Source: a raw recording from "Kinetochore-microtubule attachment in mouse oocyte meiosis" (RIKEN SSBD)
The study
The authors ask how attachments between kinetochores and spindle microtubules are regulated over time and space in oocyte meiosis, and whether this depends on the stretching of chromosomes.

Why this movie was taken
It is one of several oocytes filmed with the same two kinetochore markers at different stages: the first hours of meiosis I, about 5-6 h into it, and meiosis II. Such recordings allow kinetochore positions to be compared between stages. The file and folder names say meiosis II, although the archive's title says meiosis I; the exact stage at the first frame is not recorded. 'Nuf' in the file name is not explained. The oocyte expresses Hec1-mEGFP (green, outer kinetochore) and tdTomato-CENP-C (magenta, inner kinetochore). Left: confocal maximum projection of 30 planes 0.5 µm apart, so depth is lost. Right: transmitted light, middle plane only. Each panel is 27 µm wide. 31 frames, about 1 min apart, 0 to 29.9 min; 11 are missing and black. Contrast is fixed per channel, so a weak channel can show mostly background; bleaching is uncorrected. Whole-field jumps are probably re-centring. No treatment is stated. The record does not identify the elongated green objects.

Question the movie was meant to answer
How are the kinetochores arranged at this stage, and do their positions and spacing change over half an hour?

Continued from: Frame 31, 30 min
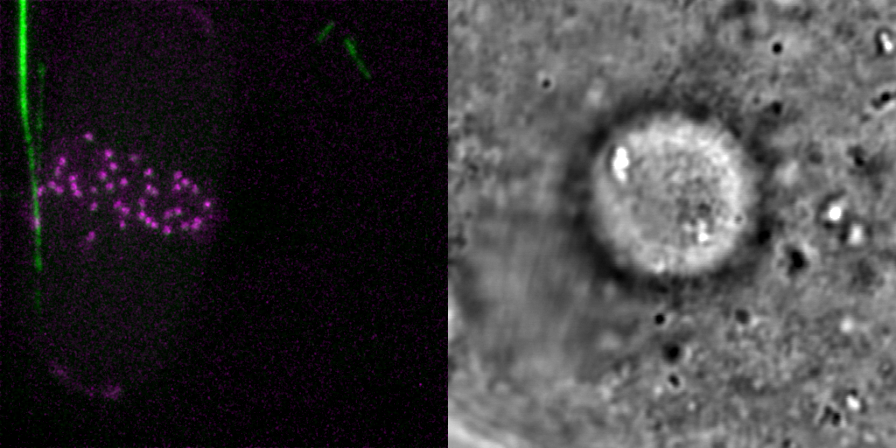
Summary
In this mouse oocyte, microtubules probably hold the chromosomes near the spindle equator through their kinetochores. CENP-C marks several dozen kinetochores in a loose band, about 11 µm long, with one scattered end; Hec1 is fainter but present at nearly all of them. From 5 to 29 min, weak CENP-C arcs, probably marking the poles, stay about 24 µm apart with the band roughly midway. The spindle therefore looks like a steady metaphase: it does not elongate, and no kinetochores separate toward the poles.

Individual kinetochores shift by up to about 1 µm and often reverse (7, 11, 14, 20 and 24 min). This probably reflects kinetochore microtubules growing and shortening, although turning in depth could mimic it. The band also turns by about 5° and back (14 and 16 min). Beneath these fluctuations it slowly tightens: axial scatter about its midline falls from 1.7-1.8 µm (0-5 min) to about 1.3 µm (29-30 min). An outlying group of about four foci thins to one isolated kinetochore by 14 min, and from 22 min that one comes nearer too. Late congression fits, but a slight change of tilt in depth would also narrow the projected band.

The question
Partly answered. The kinetochores form a loose, incompletely aligned equatorial band (0, 7 and 17 min) that persists for half an hour while becoming about a quarter narrower. The one pair followed, joined by faint CENP-C haze that probably marks its chromosome, stays about 1.6-2.4 µm apart without a trend, so no lasting loss of tension is evident. Sister centromeres in mouse meiosis II metaphase are reported at 1.6 ± 0.2 µm [PMC6680117], and edge pairs in the 5 h meiosis I oocyte of this series lie about 2.5-3 µm apart. This leans toward meiosis II, as the file name says, without proving it.

After removing a constant offset between channels, Hec1 lies slightly farther poleward than CENP-C on each side of the band. The shift is only tens of nanometres but recurs in nearly every frame, and the 5 h oocyte shows it more strongly. In the followed pair, Hec1 is on average about 0.06 µm farther apart than CENP-C. Both fit bi-orientation for the population, but neither proves any single attachment. Spacing across all chromosomes cannot be measured, because projection and missing frames prevent reliable pairing. Both markers fade by roughly a quarter to a third together, as bleaching would cause.

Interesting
First, CENP-C signal collects in polar arcs (0, 7 and 30 min). Polar patches also appear in the other spindles examined, in both meiosis I and II, so they are not peculiar to this oocyte. Tagged protein might bind pole material, or they might be background; the cause is unsure. Staining for pericentrin and endogenous CENP-C, plus an oocyte without the tag, would test this.

Second, a Hec1-channel filament's tip passes from the far side of the band to the cortical side between 7 and 22 min, without visibly dragging kinetochores. Similar filaments occur in other oocytes with this construct, abundantly around the nucleus before meiosis resumes, so they are probably Hec1-mEGFP assemblies; kinetochores still carry Hec1. Lower expression, Hec1 immunostaining and bleach marks would test identity and distinguish growth from sliding.

Third, the band's compact end overlaps the round body in projection, while the opposite end is scattered. The body does not keep its place: relative to the kinetochores it drifts about 2.5 µm cortexward over the half hour. It might confine chromosomes or be carried by cytoplasmic flow. Similar bodies lie near the spindle in two other oocytes labelled meiosis II, so comparing oocytes with and without them in 3D would test any influence.

